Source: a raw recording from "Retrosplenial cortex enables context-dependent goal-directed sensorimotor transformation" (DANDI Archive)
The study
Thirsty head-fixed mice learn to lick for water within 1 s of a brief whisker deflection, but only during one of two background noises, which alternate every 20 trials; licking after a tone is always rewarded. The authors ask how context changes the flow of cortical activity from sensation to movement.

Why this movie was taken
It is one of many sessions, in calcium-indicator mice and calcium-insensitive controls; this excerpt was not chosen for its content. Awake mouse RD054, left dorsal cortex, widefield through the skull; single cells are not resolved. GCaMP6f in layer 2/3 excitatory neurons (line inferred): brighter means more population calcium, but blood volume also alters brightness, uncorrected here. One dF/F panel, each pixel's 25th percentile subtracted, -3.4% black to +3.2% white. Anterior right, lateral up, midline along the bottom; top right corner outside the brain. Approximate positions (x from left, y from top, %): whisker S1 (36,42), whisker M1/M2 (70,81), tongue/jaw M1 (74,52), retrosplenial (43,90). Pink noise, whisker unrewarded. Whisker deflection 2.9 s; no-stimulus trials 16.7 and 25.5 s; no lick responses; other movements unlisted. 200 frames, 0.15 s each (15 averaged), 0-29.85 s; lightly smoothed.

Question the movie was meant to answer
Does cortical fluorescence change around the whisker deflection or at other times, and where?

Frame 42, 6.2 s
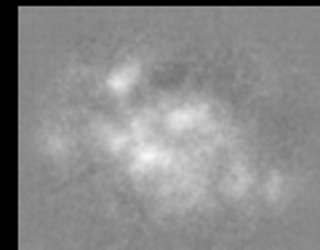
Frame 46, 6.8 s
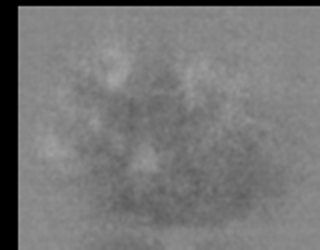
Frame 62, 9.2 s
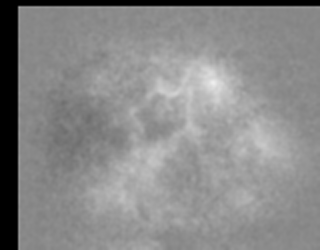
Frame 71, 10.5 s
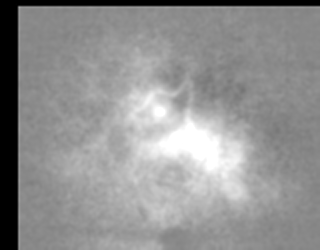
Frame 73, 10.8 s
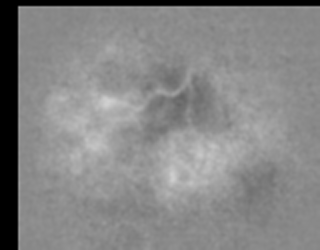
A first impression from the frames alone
Two distant compact sites, probable S2 and trunk/hindlimb cortex, reappear as a fixed pair. Seen: both sites brighten in almost the same places at 6.2, 11.8, 12.3 and 29.9 s, and both remain as remnants at 6.8 s when most cortex between them is low. The pair appears inside very different wider patterns: a broad rebound, the fade of the mouth-forelimb burst, a limb burst and a posterior activation. Known: S1 and S2 are reciprocally connected and somatotopic. Inference: the pair could be matching body representations in S1 and S2, recruited by one body part or by shared thalamic drive. If so, spontaneous activity carries a readable body-part signature.

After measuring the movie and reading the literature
Two distant touch-cortex spots brighten together
In both recordings of one awake mouse, two small patches of cortex about 2.6 mm apart, probably in the primary and secondary touch areas, brightened and dimmed together, and three of three other calcium-indicator mice showed a similarly spaced but less distinct pair; what body part or cause they reflect was not tested.

What the pair is, in body terms, is untested: no touch map, body video, haemodynamic correction or silencing was available. What is seen is a robust pairing in one mouse. Two compact patches in RD054, one near the atlas point for whisker S2 and one about 2.6 mm medial, brighten together at 6.15, 11.85 and 12.3 s and persist weakly at 6.75 s. At 29.85 s the pair is weaker and about 0.3 mm displaced, and 11.8 and 12.3 s are one episode with movement relief, so the stills show three episodes.

The whole trace is more convincing than the stills. Each patch is the other's best distant partner, with r about 0.9 overall, 0.7 without the large episodes and 0.6 in the last 11 s. The pairing survives global regression and removal of ten large-scale components (0.78 against at most 0.46 for shifted data). Chosen in one half of the clip, it gives 0.81-0.87 in the other, and 0.90 in low-motion frames. Some of the brightest frames lack it. The second session, 1 of 1, gives the same positions (r 0.80).

In other mice the case is weaker. RD054's coordinates fail in all three. A shifted pair with similar spacing is present in 3 of 3, and an offset scan of their mean peaks next to RD054's offset, against ranks 46-48 of 179 in the one GFP movie. But each mouse has one clip, other distant pairs are as strong, and half-by-half selection finds different places. GFP correlations are also high, though unspecific.

The best explanation is ordinary: connected S1 and S2 sites sharing input, often in movement-like episodes (inference, 60%). Hindlimb or trunk is a guess from position (35%). On 1 of 3 RD054 whisker trials both patches rose in the stimulus frame before the lick, so the lateral patch may overlap whisker S2. Ten S1 seeds gave no orderly S1-to-S2 map.

Per-pixel scaling and light smoothing cannot create a selective link across 94 px; averaging hides lags under 0.15 s, and a 30-s excerpt may favour a few movements. In the passages read, the source paper uses 1-mm task-area seeds and does not mention this pair. Spontaneous networks following axons (PMC5328594) and body-part-like motifs (PMC7026117) are known. What may remain new is the compactness, session stability and similar spacing. Touch maps, video and many GFP sessions would decide.

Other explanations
1. L is whisker S2 or mixed cortex and M a medial somatosensory or parietal site, co-recruited by whisking, posture or arousal without matching body maps: 25%. For: the 17.0 s trial; no video. Against: wS1 is not in the seed map; whisker-evoked lateral peaks in RD042 (118,56) and RD039 (104,62) lie off their pair sites (96,68) and (100,76), though these evoked peaks are single or two-trial and include licking.
2. Blood volume, vessels or movement: 8%. Against: fast coupling, low-motion frames r 0.90 and 0.81 in RD054, non-vessel shape. For: no haemodynamic correction; the GFP clip's chosen pair also reaches r 0.68, 0.62 in low-motion frames and 0.48/0.79 by half, and its r at the RD054 offset is 0.60 against a shift maximum of 0.56. GFP is separated by lack of spatial specificity (top 31% of offsets; held-out percentile 86-89), not by low r.
3. Global activity seen through two locally bright windows: 6%. Against: no relation to the global signal, pair absent on some brightest frames, survives component removal. For: no baseline image to check.
4. Selection by eye: under 1% in RD054 (held-out halves, second session). For the single clips of RD049, RD039 and RD042 it is more serious: the pair chosen in the second half differs in place from the first in all three, and other far pairs are as strong or stronger.

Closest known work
Nearest opened: PMC5328594 (passages): seed-pixel maps of spontaneous GCaMP activity in anesthetized and awake mice; states that consensus networks reflect cortical axonal projections (citing Mohajerani 2013). Same method and kind of linkage. Left as new: a compact sub-areal lateral-medial somatosensory pair, its stability across sessions and its similar spacing between mice; I did not find these in the passages read.
PMC7026117 (opened, passages): spontaneous motifs matching forelimb, hindlimb and whisker responses, anesthetized and quietly awake, voltage dye. Same body-part-motif idea; template based, no fixed two-spot pair in the passages read.
PMC6814845 (opened, passages): spontaneous seed maps from hindlimb and forelimb S1 under light anesthesia; broad regions, nerve ligation.
PMC8795561 (opened, passages): S2 driven mainly by S1; spontaneous somatosensory networks mostly ipsilateral; mouse fMRI, anesthetized.
PMC6004823 (abstract only): somatotopic wS2-to-wS1 feedback. PMC8489558 (abstract only): spontaneous cell-level functional connectivity in wS1 and wS2.
Mohajerani 2013 and Vanni 2017: title searches did not return them; known from memory only, and may already show S1-S2 limb pairs.

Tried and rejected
Rejected as sufficient in RD054: global signal, large episodes, motion frames, choice of filter, chance selection.
Results against the wider reading: RD054 coordinates fail in other mice; no orderly S1-to-S2 map; RD049, RD039 and RD042 have other far pairs of equal or higher r, and held-out selection picks different places in the two halves, with test r 0.48-0.60 against 0.66-0.87 in RD054; after 10 components RD039's best pair moves to (112,48)-(172,140); GFP correlations are high though unspecific. Early whisker responses did not locate wS1 cleanly in RD054.
Processing: dF/F, the 25th-percentile subtraction and 8-bit scaling act pixel by pixel and cannot create a selective pair; 0.8 px smoothing is far too small to link spots 94 px apart. Averaging 15 frames hides any lag under 0.15 s. White or black clipping affects some large-episode frames, but the pair holds without them. My own local-contrast filter can make ringing, but only nearby, and global regression without it gives the same partner. A 30-s excerpt may over-represent a few movement episodes.

